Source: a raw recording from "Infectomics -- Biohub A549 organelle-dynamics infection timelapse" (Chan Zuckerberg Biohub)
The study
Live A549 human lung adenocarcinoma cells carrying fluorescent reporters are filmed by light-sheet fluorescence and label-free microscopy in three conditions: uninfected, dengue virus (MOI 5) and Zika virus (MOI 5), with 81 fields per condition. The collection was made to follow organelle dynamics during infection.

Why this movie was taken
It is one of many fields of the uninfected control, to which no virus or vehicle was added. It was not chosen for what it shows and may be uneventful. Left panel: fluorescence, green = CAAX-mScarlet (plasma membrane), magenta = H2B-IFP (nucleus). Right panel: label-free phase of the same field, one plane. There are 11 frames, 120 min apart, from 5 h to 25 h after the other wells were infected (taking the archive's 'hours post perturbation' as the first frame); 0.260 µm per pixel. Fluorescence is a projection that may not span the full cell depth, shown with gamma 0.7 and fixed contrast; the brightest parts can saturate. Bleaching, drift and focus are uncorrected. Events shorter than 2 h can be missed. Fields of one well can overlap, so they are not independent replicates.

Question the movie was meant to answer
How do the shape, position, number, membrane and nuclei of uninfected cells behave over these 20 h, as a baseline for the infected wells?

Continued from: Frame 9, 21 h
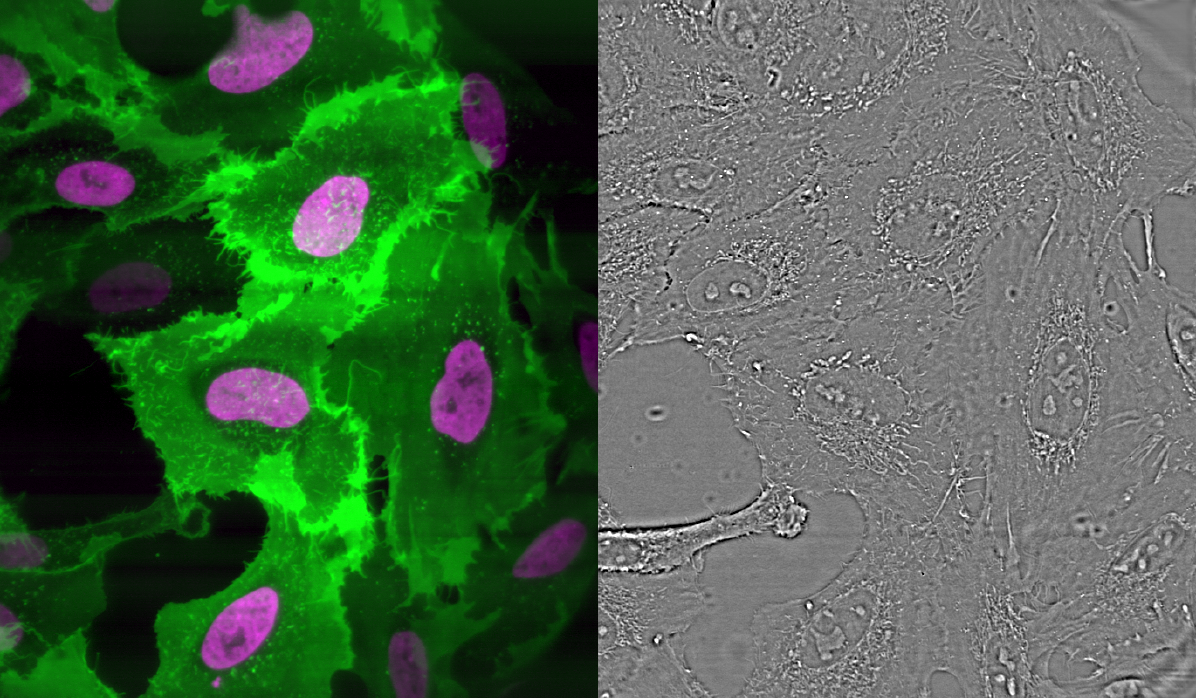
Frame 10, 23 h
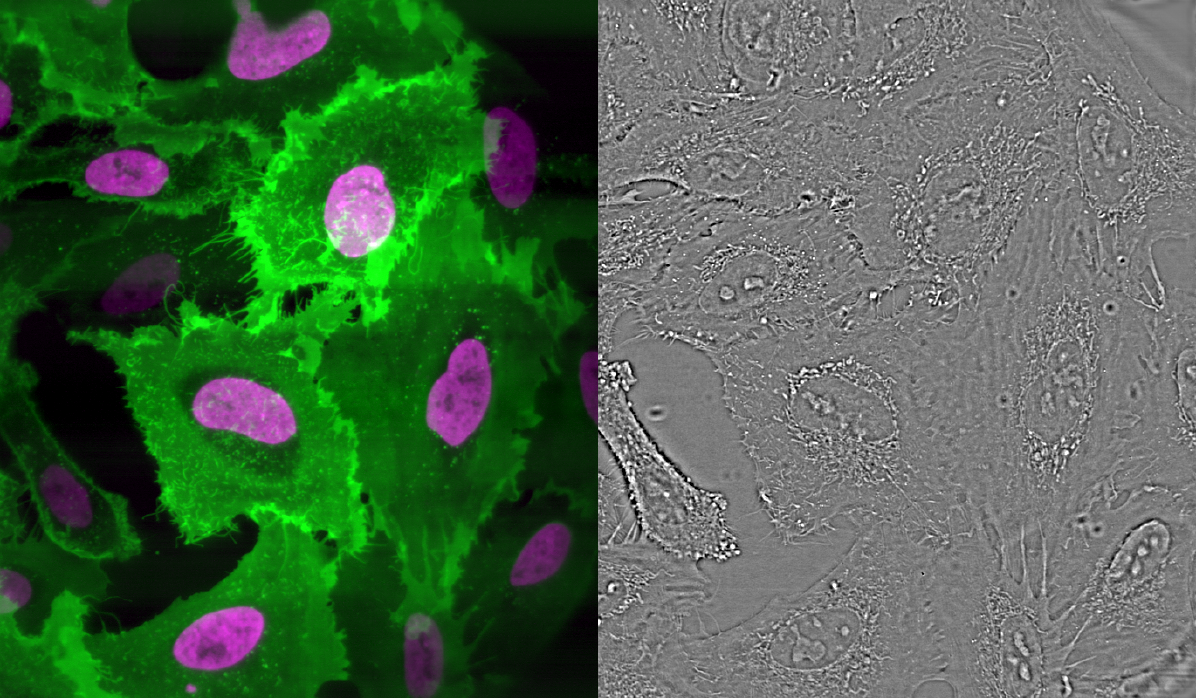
The incoming lower-left cell has given up its advance toward the upper central cell and turned. Its long process and ruffled tip are gone, its nucleus has moved about 18 µm further in, and it now has a broad, ruffled front facing the lower-left cell, with a narrow tail behind. It was probably repolarising: the old protrusion lost adhesion while actin built a new front. The bare areas it had separated are joined again, though the flat cell remains below it and a CAAX-rich cell from beneath has now met the lower-left cell.

The upper and upper central cells have let their broad overlap slide apart, leaving small gaps bridged by thin strands. Long, probably retraction, fibres on the upper cell's side facing the dim cell fit its margin drawing in. The lower-left cell has withdrawn its CAAX-rich flap, keeping a narrower contact, so such overlaps last only hours. The upper central cell is flatter-edged, with short probable microvilli across its surface.

No nucleus is in mitosis. The budded nucleus remains a deep crescent. The lower central nucleus again shows a distinct lobe and notch, and the lower-left speck persists.

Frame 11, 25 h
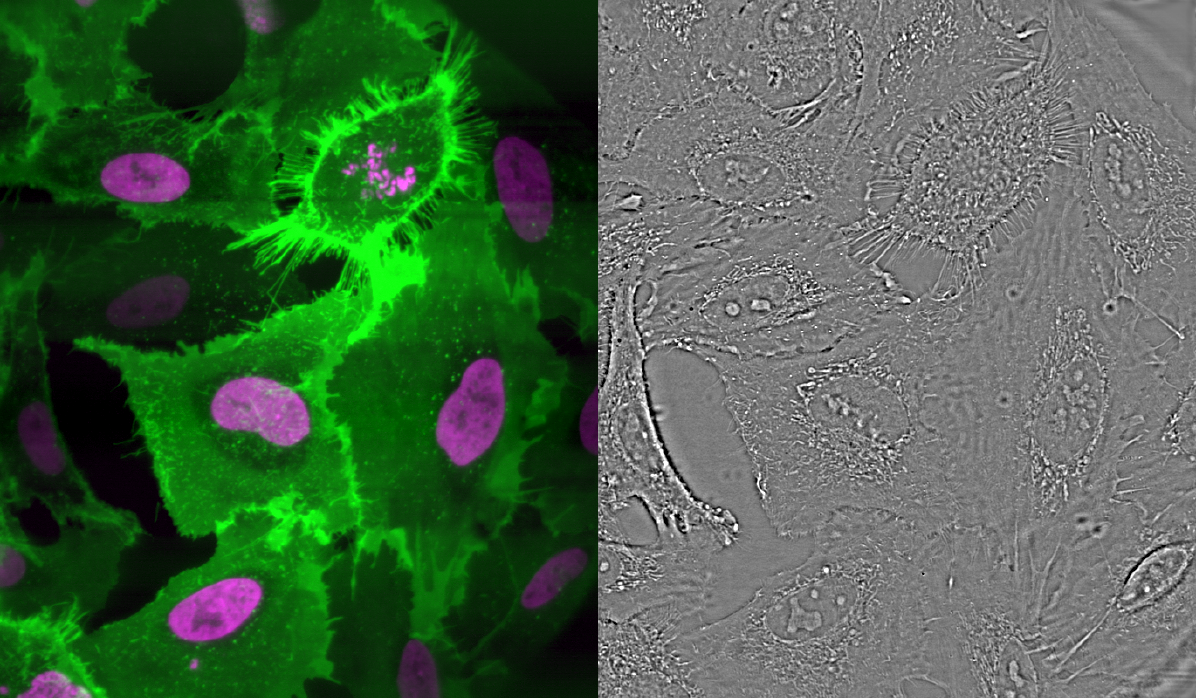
The upper cell has entered mitosis, the third probable division in this field. Its smooth nucleus of 23 h has become separate, dense H2B clumps with no nuclear outline in either view, fitting prometaphase: the envelope is gone and no metaphase plate has formed. The projection holds only about a quarter of the 23 h nucleus's H2B signal, so some chromosomes may lie outside its depth, and one frame cannot show whether alignment will be normal. The cell has contracted but is not yet fully round, leaving a radial fringe of retraction fibres that probably mark its old adhesions. Irregular clumps without blebbing make apoptosis unlikely.

As it drew in, the gap toward the dim cell widened and most of the CAAX overlay on the upper daughter's nucleus vanished, supporting a neighbour's lamella. It keeps a dense, folded contact with the upper central cell.

The incoming lower-left cell has reversed again, its nucleus about 16 µm back and its broad front narrowed to a ruffled process. Below it, the CAAX-rich cell has brought its bright nucleus into view against the lower-left cell, so migration is still adding cells. The budded nucleus has almost left the field. The lower central lobe and lower-left speck persist. Without virus, this baseline thus already includes division, reversible gaps, migration across the field edge and irregular nuclei.

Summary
These uninfected A549 cells behave as a motile, dividing epithelial island. They extend and withdraw lamellae, overlap and separate at their margins, and leave retraction fibres where adhesions outlast withdrawal. Between 5 and 9 h the cells lost a long tether and closed gaps. At 11 h the dim right-hand cell was in prometaphase, and by 13 h two similarly dim interphase nuclei flanked its place. A lower-right cell had probably just divided at 17 h, and one daughter had respread by 19 h. The upper cell was in prometaphase at 25 h, its outcome unseen. Meanwhile the seam between the upper and upper central cells sealed at 15 h, split by 17 h, resealed by 19 h and overlapped broadly at 21 h before parting again. An incoming lower-left cell advanced at 19 to 21 h, turned by 23 h and reversed by 25 h, while other cells moved in below it. Contacts and fronts were therefore provisional, lasting hours. No clear apoptosis was seen.

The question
The movie answers partly. Shape and membrane are clearest: cells spread, contracted and remade CAAX-rich contacts throughout, best shown at 9, 15 to 19 and 21 to 25 h. Positions changed continually, and cells crossed the field edge (9, 11, 15 and 19 to 25 h). Labelled nuclei, including those cut by the edge, rose from 11 at 5 h to about 15 at 25 h, but migration and division both contributed, so this is not a growth rate. Most nuclei stayed smooth and in interphase, while mitotic changes appeared at 11, 17 and 25 h, and lobed nuclei were present from the first frame. Two-hour sampling hides how divisions proceeded, and one small field cannot set the baseline's variability or establish a difference from infected wells.

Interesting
1. Irregular nuclei last and change. A chromatin bud stayed on one nucleus from 5 to 23 h, switching flank at 15 h before that nucleus bent into a deep crescent at 21 to 23 h. A tiny bud on the lower-left nucleus at 9 and 11 h was replaced by a detached speck from 13 to 25 h, with no mitosis seen between. This could be a micronucleus shed in interphase, as described in other cells (PMC3206950), or an older one uncovered by movement. A budded nucleus also occurs in another uninfected field of this well. Persistence is fairly certain, cause is not. Lamin, DNA and centromere staining with faster three-dimensional imaging would test it.

2. Division may be slow. The upper central and lower central cells stayed in view for 20 h without dividing, and only three probable divisions occurred. At the 21 h between divisions measured for A549 elsewhere (PMC4964947), eleven cells kept in view would give about ten. Cells leaving the field, chance, missed divisions or light stress could explain this. Confidence is low. Track many fields with a cell-cycle reporter and compare with unilluminated wells.

3. A reporter-poor cell very probably occupies the round CAAX-dark area near the top. At 21 to 25 h phase shows a nucleus with nucleoli there, and a very faint H2B oval coincides with it. Fluorescence therefore undercounts cells. Confidence is fairly high. A whole-cell or DNA dye would settle it.

